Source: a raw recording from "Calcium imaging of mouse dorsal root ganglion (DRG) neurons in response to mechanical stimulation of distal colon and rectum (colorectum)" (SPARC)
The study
The authors keep DRGs connected to the excised colorectum and image neurons while the gut is distended (15 and 60 mmHg), sheared by fluid flow (20-30 ml/min), then exposed to acidic hypertonic or inflammatory solutions. They aim to characterise the afferents' chemosensitivity and map where they lie.

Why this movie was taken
It is one of many recordings across ganglia, mice and stimuli. It films the T12 DRG of a 15.5-week female (saline group); the file name indicates mucosal shear. VGLUT2 neurons express GCaMP6f, brighter when calcium rises. Widefield. Top: deposited fluorescence, reduced in size. Bottom: same field, aligned, showing each spot's rise over baseline relative to its surroundings (black none, white 8%), lightly smoothed; it hides field-wide changes, and focus shifts, movement, debris or dust can light it up. 175 frames, 0 to 34.8 s, about 0.2 s apart; one in 12 of 2100 kept, so brief events can be missed. Stimulus onset and scale are not recorded; the record's pixel size and frame rate do not fit this file. Only a small share of the neurons serve the colon. The recording may be uneventful.

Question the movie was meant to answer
Do any neurons in this ganglion change calcium during colorectal mucosal shear, and if so which and when?

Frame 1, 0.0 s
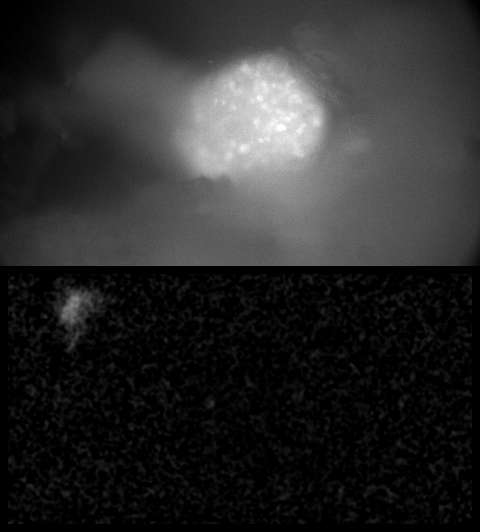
The T12 ganglion holds the cell bodies of sensory neurons, each sending one axon branch to the periphery and another to the spinal cord. A few of them probably reach the colorectum through the splanchnic nerves, whose colorectal cell bodies lie in the T10 to L1 ganglia [PMC12401814]; most serve skin, muscle and other targets. In such afferents, fluid shearing the mucosa could open mechanically gated channels at the endings. Spikes would travel up the axon and invade the soma, where voltage-gated calcium channels admit calcium and GCaMP6f brightens. The experiment asks which somata receive that message.

At this moment nearly all of the ganglion appears quiet. Dozens of somata stand out as bright spots over a haze of out-of-focus neurons, but this steady brightness mixes GCaMP6f expression, resting calcium and depth, so a bright cell is not necessarily a firing one. One soma-sized speck in the left part of the ganglion stands clearly above the noise, so one neuron may already hold raised calcium from spikes before the recording began, though a single frame cannot prove it. The largest rise lies well outside the ganglion, beside the dim tissue extending from it, perhaps a root or nerve. Its broad, trailing shape is unlike a round soma, so drifting material or shifting tissue is more likely than neuronal calcium. Whether shear has begun is unknown.

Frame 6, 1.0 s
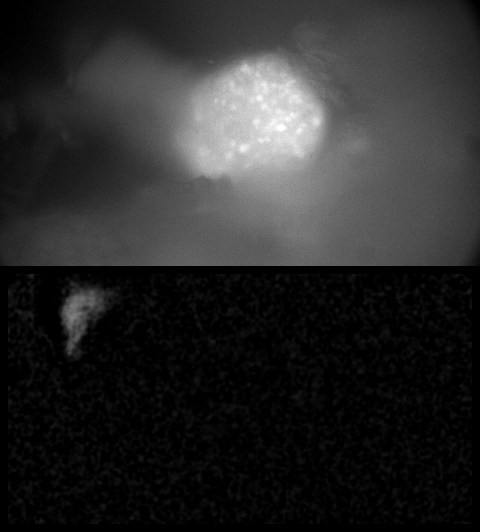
One neuron is probably finishing a small calcium transient. The speck in the left part of the ganglion stays in place and nearly full strength to 0.2 s, has fallen by almost half at 0.6 s and is lost in noise soon after 1.0 s. GCaMP6f signals generally fall over hundreds of milliseconds as pumps and buffers clear calcium, so this looks like the tail of a brief burst, or even one spike, that began before the recording. The ganglion itself does not move over this second and neighbouring somata hold steady, so a focus shift explains it poorly. The rise is only a few percent at most, and nothing ties it to shear.

No other soma begins a clear response. The patch outside the ganglion spreads toward it and along its tail, while a dark margin opens on the far side. That pairing fits tissue or material moving better than calcium in a neuron.

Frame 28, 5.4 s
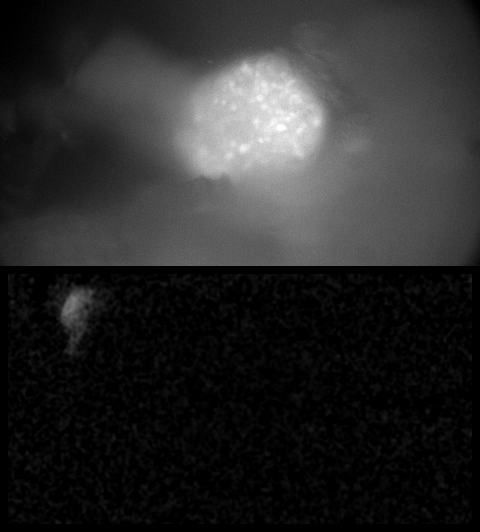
One neuron in the left part of the ganglion probably fires again. Its soma-sized spot jumps up at 2.4 s, peaks at 2.6 s and is back near baseline by 3.2 to 3.4 s, at the same place as the speck seen at the start. A fast rise and a half-decay of about 0.6 s are what a few spikes, or even one, would leave as pumps and buffers clear the calcium; in an L5 to S1 version of this preparation GCaMP6f transients follow single action potentials [PMC6513768]. A second, weaker spot appears near the lower middle from about 3.6 to 4.8 s, only just above the noise, so it is a candidate at most. No soma holds a calcium rise through the interval, as a neuron firing steadily under shear probably would.

The patch beside the ganglion now looks clearly mechanical. It is compact at 2.4 s, broadens with dark margins on both sides at 3.2 to 4.0 s, then shrinks back by 5.4 s. This repeating change of shape suggests tissue or loose material swaying, perhaps with bath flow or tugging from the attached gut. Whether that motion marks the shear itself is unknown.

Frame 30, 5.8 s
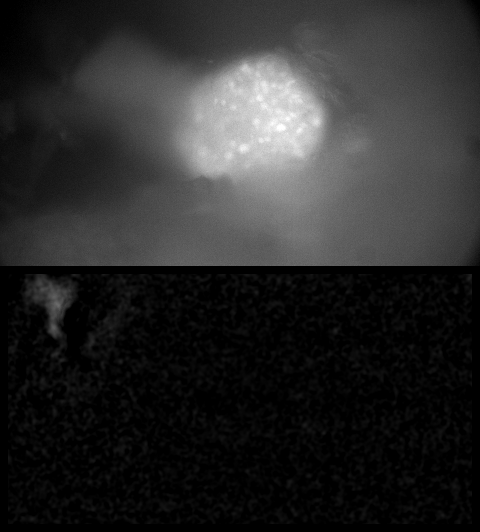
The ganglion's neurons stay quiet over these 0.4 s: no soma rises above the noise, so no colonic afferent is visibly reporting shear. A weak response, or a calcium change shared across the whole ganglion, would not show here.

The tissue beside the ganglion, perhaps a root or nerve, probably shifts again. The patch at its outer end dims and loses its tail by 5.6 s. By 5.8 s the bright area lies farther from the ganglion, with a dark gap where the patch had been and a faint band on the ganglion side. A calcium rise in fixed axons or cells would brighten and fade in place, whereas this bright area relocates within about 0.2 s and leaves a deficit behind, which supports the earlier reading of swaying tissue or loose material. The somata show no matching bright and dark edges, so the ganglion itself seems to hold steady, and this motion is unlikely to be hiding a strong neuronal response.

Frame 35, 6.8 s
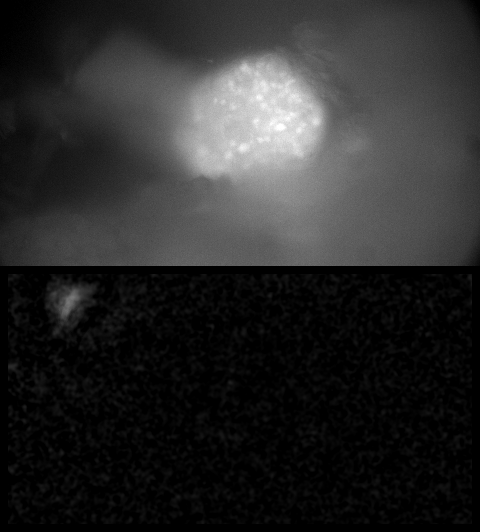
The ganglion's neurons stay almost silent during this second, so firing strong enough to hold somatic calcium clearly above its surroundings is still not seen. A faint speck left of the ganglion's centre begins to emerge at 6.6 to 6.8 s, but it is narrower than a typical soma here and barely above noise. If shear is already on, the colonic afferents here are either few, weakly driven or out of focus; if it is not, this is simply resting behaviour.

The material beyond the dim tissue beside the ganglion appears to swing back. Its bright area sits farthest out at 5.8 to 6.0 s, with the dark gap at its widest, then shifts toward the ganglion at 6.2 s. The gap narrows and has largely closed by 6.8 s, leaving a compact patch much as at 5.4 s. The ganglion itself slides by a small fraction of a soma's width between 5.8 and 6.4 s, while tissue below it stays fixed, so the tug probably reaches the ganglion too. Such an out-and-back excursion points to something flexible being pushed and recoiling rather than drifting away. Pulsing bath flow or tugging by the attached gut could drive it, but the movie cannot separate them.

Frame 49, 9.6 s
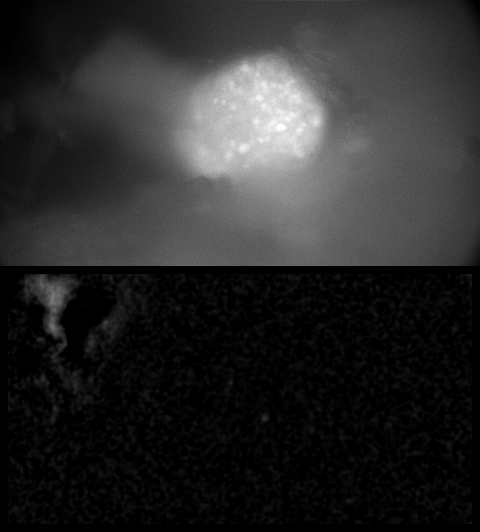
One neuron near the lower middle of the ganglion begins to raise its calcium, while a smaller spot brightens separately. The neuron's soma-sized spot appears by 7.6 to 7.8 s, weakens at 8.6 s without reaching baseline and climbs again at 9.2 to 9.6 s. A few spikes admitting calcium faster than it is cleared could produce this uneven start. The smaller spot, left of the ganglion's centre, peaks around 7.6 s, dips at 8.6 s and is still present at 9.4 s before weakening. It is narrower than the active soma, so it may be a small or partly hidden cell, or not a soma at all. Persistence in place argues against random noise, but both rises are small and cannot be tied to shear or to the colon: spontaneous firing would look the same.

The flexible material outside the ganglion is mostly compact from 7.8 to 8.6 s, then swings outward by 9.6 s, leaving a wide dark gap on its ganglion side. The neuron's renewed rise overlaps that swing, but it was already present while the material was compact, and the excursion at 5.8 s lit no soma, so motion alone explains it poorly.

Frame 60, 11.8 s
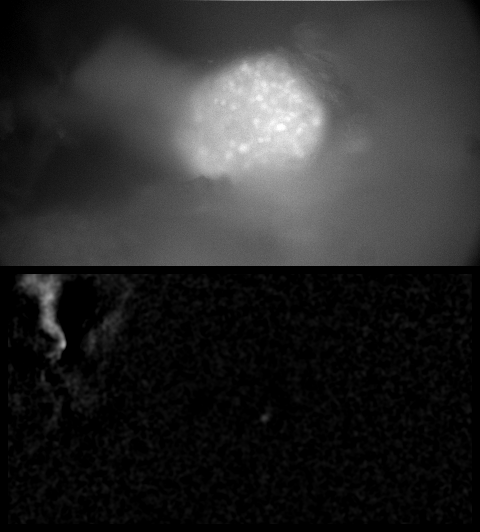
One neuron near the lower middle of the ganglion now holds its calcium up rather than flickering. Its soma-sized spot is present in every frame from 9.6 to 11.8 s, climbing to about 10.6 s and sagging slightly after, at a site beside the brightest somata, on a cell barely brighter than its surroundings. It is the best candidate so far for sustained activity. GCaMP6f would fade well within two seconds after a few spikes, so repeated firing is probably replenishing the calcium. The rise remains small. The left neuron that was active at the start and at 2.6 s gives another brief transient, peaking at 10.2 s and lost by 10.8 s, more like a brief burst or single spike.

The material beyond the ganglion stays displaced outward throughout instead of recoiling, as a steady push or pull would cause. Sustained flow through the gut could do this while driving the neuron, but that is a guess, and the overlap also leaves a slight local tilt or focus shift possible. Neighbouring bright somata show no similar rise, which favours calcium.

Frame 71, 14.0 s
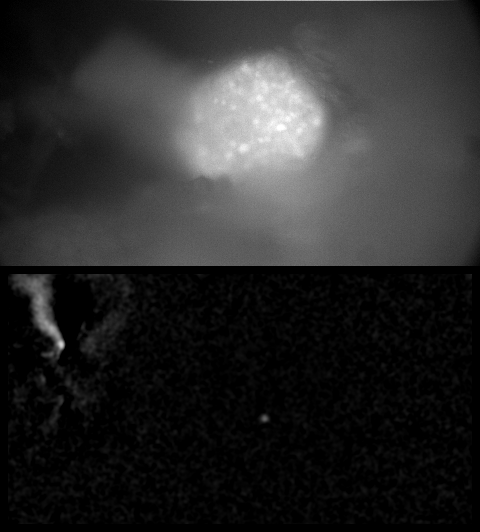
One neuron in the lower middle of the ganglion keeps its calcium raised and seems to be adding to it. Its spot is present in every frame, weaker at 11.4 to 11.8 s and more compact and brighter by 13.6 to 14.0 s, though still only a few percent above baseline. Having lasted more than four seconds, this rise is longer than GCaMP6f would take to fade after a few spikes, so repeated firing is probably letting calcium in faster than pumps clear it.

No other neuron joins it, which fits a sparse input but also spontaneous activity in a single cell. The flexible material outside the ganglion stays displaced and creeps slightly farther outward, so a sustained pull remains possible. A tilt or focus shift should also alter neighbouring somata, and they stay at noise level. Without the shear timing, the response cannot be assigned to the colon.

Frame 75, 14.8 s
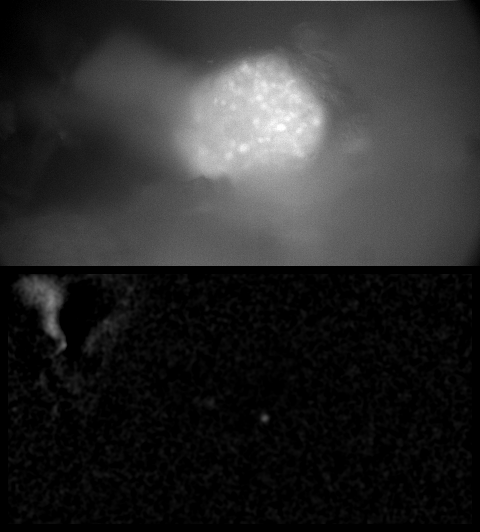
The lower-middle neuron's calcium passes its peak but stays raised, probably because continued firing now falls slightly behind clearance by pumps and buffers. Its spot remains compact in every frame, brightest at 14.0 s and about 15 percent weaker by 14.6 to 14.8 s.

The flexible material outside the ganglion starts to relax over the same time: its bright area edges back toward the ganglion from about 14.4 s, most clearly by 14.8 s, and fainter streaks beyond its tip fade. This return is much slower than the earlier recoil, suggesting a pull that is easing rather than released. The neuron's signal and the displacement therefore ease together, which would fit traction helping to drive the neuron or a small local movement adding to the signal. Other somata show no matching change, so the second is the weaker reading.

A second soma-sized patch appears in the left part of the ganglion at 14.8 s, at the site of the intermittently active cell, as a new burst or spike there would produce. Neither signal can be assigned to shear.

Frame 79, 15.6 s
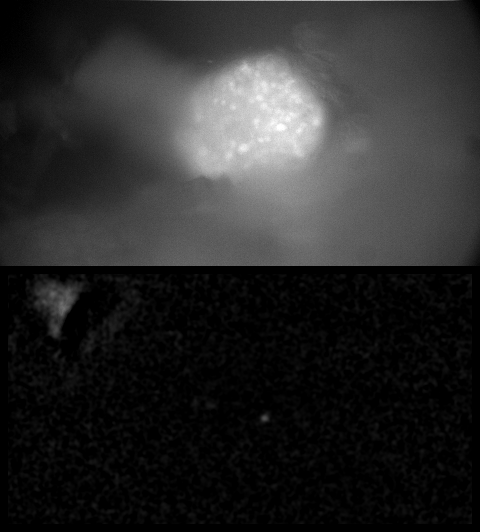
A second neuron, in the left part of the ganglion, probably fires a brief burst or single spike while the lower-middle neuron keeps its calcium raised. The left cell's spot, new at 14.8 s, peaks at 15.0 to 15.2 s, has roughly halved by 15.6 s and is close to baseline soon after. A fast rise followed by calcium clearance would give this time course, and the site matches the earlier brief transients, so this cell fires repeatedly at irregular intervals. The rise is still only a few percent.

The lower-middle neuron's spot declines only slowly, by less than a tenth, so its firing probably continues. The two cells differ in pattern, one sustained and one intermittent, which could reflect different inputs or spontaneous activity.

The flexible material outside the ganglion keeps relaxing, its bright area moving inward and the dark gap narrowing by 15.6 s. The sustained signal falls much less than the displacement does, so it is not a simple copy of the motion, but a shared mechanical cause is not excluded and a link to shear remains unproven.

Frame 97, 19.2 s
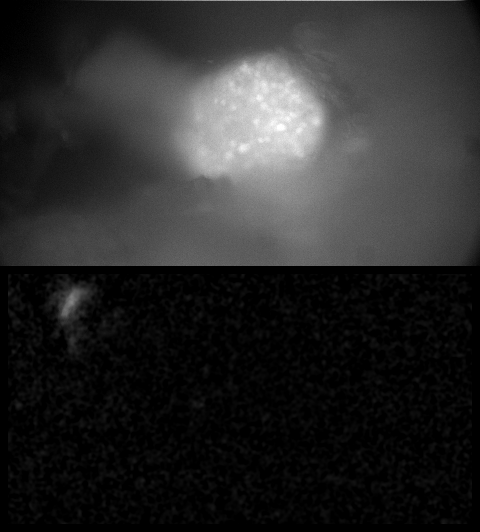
The lower-middle neuron's calcium falls back to baseline, probably because its firing slows or stops and pumps and buffers clear what remains. Its spot persists through 17.4 s, dims at 17.6 to 18.0 s, lingers weakly to 18.6 s and is lost in noise by about 19.2 s. A decline over one to two seconds is plausible for GCaMP6f after sustained firing, ending a rise of roughly eleven seconds. The left neuron shows nothing clearly above noise after 16 s.

The flexible material outside the ganglion interrupts its relaxation, swinging outward again at 16.8 to 17.4 s, then returns inward from 17.6 s until the dark gap is nearly gone by 19.2 s. The neuron's signal spans much the same period as the long displacement and ends near its end, so flow or traction could drive both. The brief outward swing brings little or no matching rise, and the ganglion and the neighbouring somata hold still, so an artefact of movement or focus is less likely than calcium, though a very local shift cannot be ruled out. Without the stimulus timing, a link to shear is not established.

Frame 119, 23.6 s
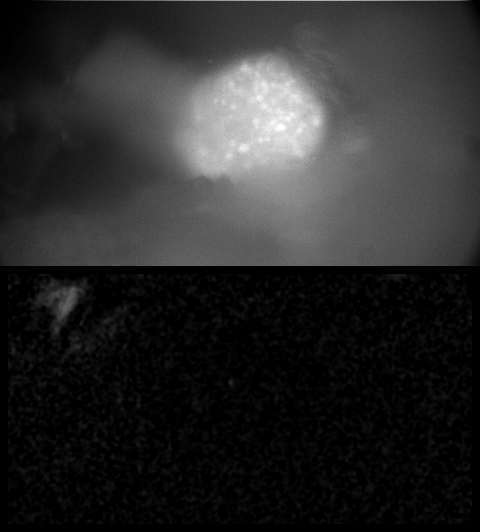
Two spots in the left half of the ganglion show weak activity, while the lower-middle neuron stays at baseline. The intermittent left neuron gives another transient: its spot rises at 21.0 s, peaks at 21.2 to 21.4 s and fades by about 22 s, at the same site as the earlier ones. A few spikes, with calcium then cleared within a second, would produce it. The smaller spot nearer the centre returns where it was seen between about 7 and 10 s. It is weak from 20.2 s, clearest at 22.6 to 22.8 s and fading by 23.6 s. Staying in place and recurring makes noise unlikely, though it is too small to identify confidently as a soma.

The flexible material outside the ganglion broadens outward at 20.0 to 20.6 s, is compact with a tail at 22.2 s, then extends outward again by 23.6 s. These milder swings do not restore the lower-middle signal, so movement alone is not enough to produce it, although the earlier displacement was larger. Neither weak spot can be tied to shear.

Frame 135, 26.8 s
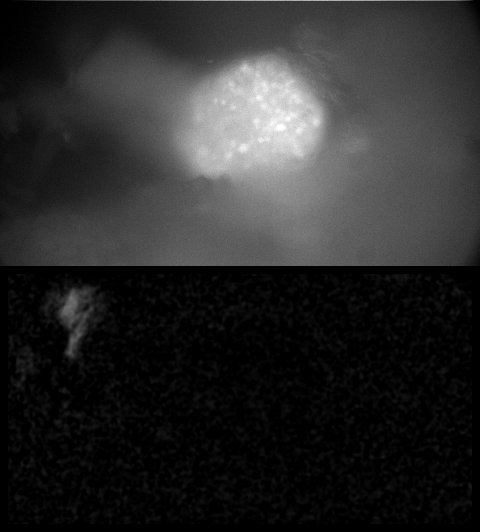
The left neuron probably fires two brief bursts. Its soma-sized spot appears at 24.2 to 24.8 s, has sunk to noise by 25.2 to 25.6 s, returns brighter at 26.0 to 26.2 s at the same place, and has largely faded by 26.8 s. A few spikes admitting calcium, then clearance by pumps and buffers with a half-decay of 0.6 to 0.8 s, would fit GCaMP6f. Recurrence at one site makes noise unlikely: this is the same intermittently active cell seen at 21.2 s and in the earlier brief transients. The rise is still only a few percent.

The flexible material outside the ganglion is displaced outward at 24.2 s, then moves back, with small reversals, until it is compact with a tail at 26.8 s. Its position is similar just before and during the second burst, so this motion explains the signal poorly. The lower-middle neuron stays near baseline, and the smaller spot nearer the centre fades out by about 25 s. Spontaneous bursting remains as plausible as a response to shear.

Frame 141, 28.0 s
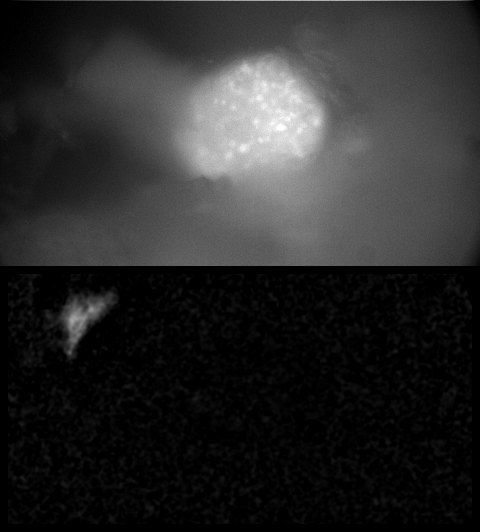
The ganglion's neurons fall quiet again: no soma rises above the noise in any sampled frame from 27.0 to 28.0 s. The intermittent lower-left neuron does not fire a further detectable burst after the one at 26.2 s, and the lower-middle neuron stays at baseline. Its long rise has now been absent for about nine seconds, so whatever produced it has not recurred. Weak firing, or spikes falling between the sampled frames, could still go unseen.

The flexible material at the outer end of the dim tissue dims and becomes more diffuse at 27.4 to 27.6 s, then changes quickly by 27.8 to 28.0 s. It brightens into a wedge with an arm reaching toward the ganglion, probably because the tissue edge is pushed or pulled that way, roughly opposite to the long outward displacement. No soma lights up with this inward swing, so the motion does not by itself produce false neuronal signals here. Its link to shear remains unknown.

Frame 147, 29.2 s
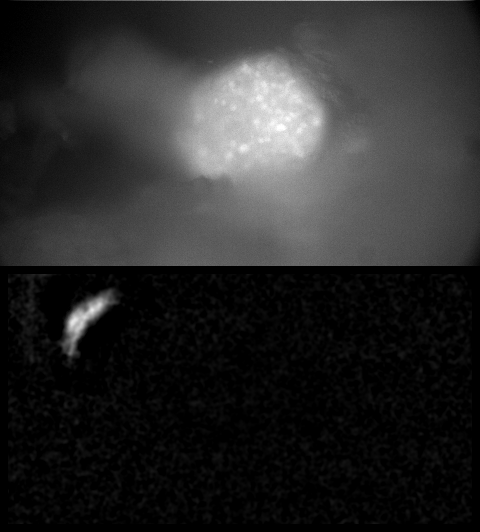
The ganglion stays almost silent. A very faint patch in its left part, clearest at 28.4 s and weaker by 29.0 s, lies just beside the intermittent neuron rather than on it and is broader and more diffuse than a soma. It barely exceeds the noise and has no sharp onset, so I would not count it as a neuronal response. The intermittent cell and the lower-middle neuron both remain at baseline.

The flexible material at the outer end of the dim tissue, perhaps a root or nerve, moves instead. Its wedge-shaped signal dims and spreads outward at 28.6 s, then tightens by 29.0 s into a bright crescent that holds at 29.2 s, closer to the ganglion than the patch was before 27.6 s. The crescent follows the dim tissue's outer edge, as if the material had folded in against that edge and now covers formerly dark background. No soma brightens with the crescent, which again suggests mechanical movement without a detectable neuronal response.

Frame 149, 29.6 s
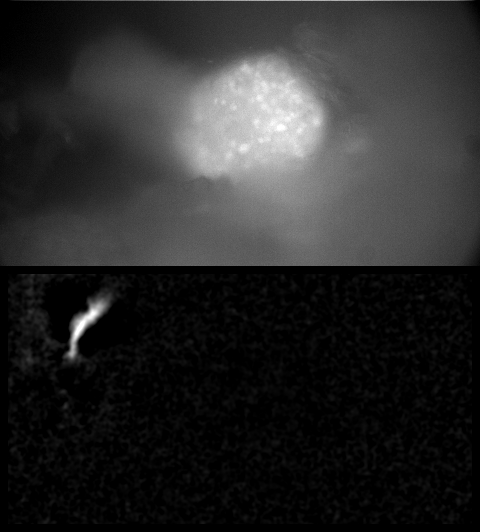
The ganglion's neurons stay silent over these 0.4 s. No soma rises above noise, and neither the lower-middle nor the intermittent left neuron resumes, so any shear-driven firing is absent, too weak to see or shared across the whole ganglion.

The edge of the dim tissue beside the ganglion, perhaps a root or nerve, shifts again. Its crescent barely changes through 29.4 s, then by 29.6 s it narrows, brightens along its core and moves slightly farther toward the ganglion, continuing the inward movement, while the outline in the fluorescence image becomes crisper. The material has probably folded more tightly against the tissue or come into better focus. Calcium in fixed axons would not move the tissue's outline, so motion remains the better reading. The somata show no matching change, and nothing here reveals whether gut traction, bath flow or something else moves the tissue.

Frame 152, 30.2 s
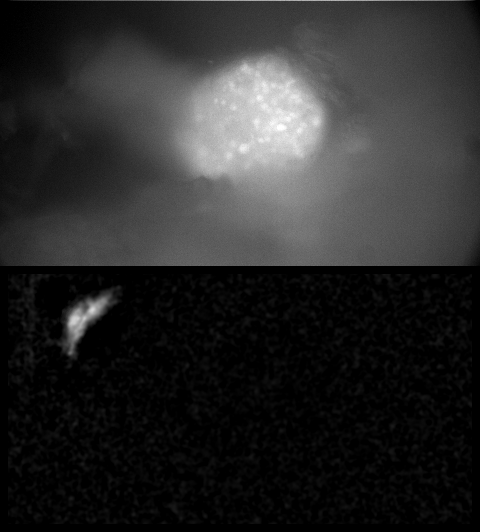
The ganglion's neurons stay quiet: no soma rises above noise through 30.2 s. The lower-middle neuron has now been at baseline for about eleven seconds, and the intermittent left neuron does not fire another detectable burst, so no afferent visibly signals shear here.

The edge of the dim tissue beside the ganglion, perhaps a root or nerve, holds still to 29.8 s, then moves within the next 0.2 s. The narrow bright band splits and widens outward by 30.0 s, and by 30.2 s it is a broader, dimmer patch with two lobes, while the tissue's outline in the fluorescence image looks softer. The edge is probably spreading outward or tilting out of focus, partly undoing the inward tightening of 29.6 s. A dark flank remains on the ganglion side, as expected for displaced tissue rather than calcium entering fixed axons. The somata show no matching change, and the force behind the movement remains unknown.

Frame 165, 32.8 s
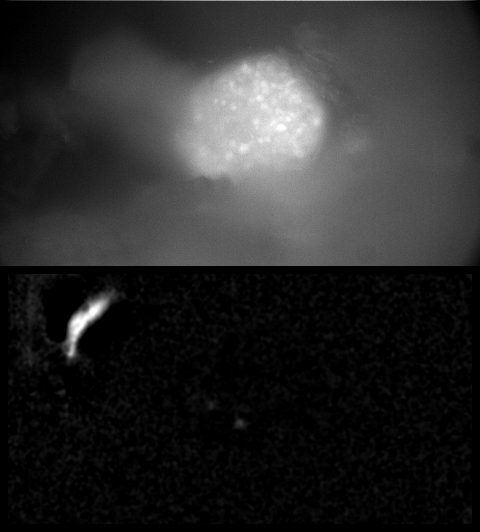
A further neuron becomes active, near the lower middle of the ganglion but about three soma widths to the left of the cell with the long calcium rise. Its soma-sized spot, absent at 30.4 s, is clear by 31.0 s, holds a plateau to 32.0 s and steps up to its brightest at 32.6 s, still strong at 32.8 s. It sits where a weaker spot flickered at about 3.6 to 4.8 s, and beside a bright soma rather than on it. Repeated spikes admitting calcium faster than pumps clear it would explain this stepwise build-up. The long-rise neuron itself stays at baseline. The intermittent left neuron also gives a transient, rising sharply at 32.4 s and peaking at 32.6 s. Both rises remain only a few percent.

The dim tissue's edge draws together again, from a split patch into a narrow, bright crescent by 32.8 s. The edge looked similarly narrow at 29.6 s while both neurons were dark, and the ganglion holds its position, so motion explains their signals poorly. The left cell's burst coincides with the second step in its neighbour; shared input or coincidence could explain that, and without the stimulus timing neither can be assigned to shear.

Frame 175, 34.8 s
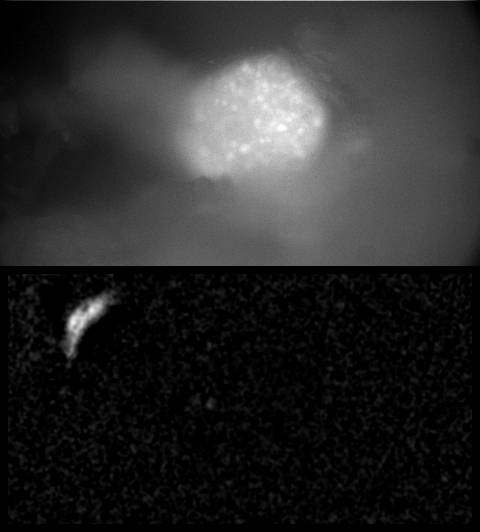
The newly active lower neuron's calcium rise ends. Its spot dims by 33.0 to 33.2 s, is barely detectable at 33.4 s and is gone by 33.8 s, as expected if firing stops and pumps and buffers clear the calcium. The episode lasted about two and a half seconds. The left neuron's transient has also faded by 33.2 to 33.4 s, but its spot returns abruptly at 34.6 to 34.8 s, at the same site and at the strength of its earlier transients, probably another brief burst.

The dim tissue's edge keeps nearly the same crescent while both signals fade, so its movement does not explain their loss. From about 33.8 s the ganglion itself slides by a small fraction of a soma's width, and the field dims by about one percent. That began after both signals had gone, and the left spot's last return is far larger than such a shift should produce.

Overall, three neurons are plausible candidates for activity: one with a single prolonged rise, one with recurring brief transients and one active near the end, all weak. Without the shear timing, the movie cannot show whether any of them responds to shear or serves the colon.

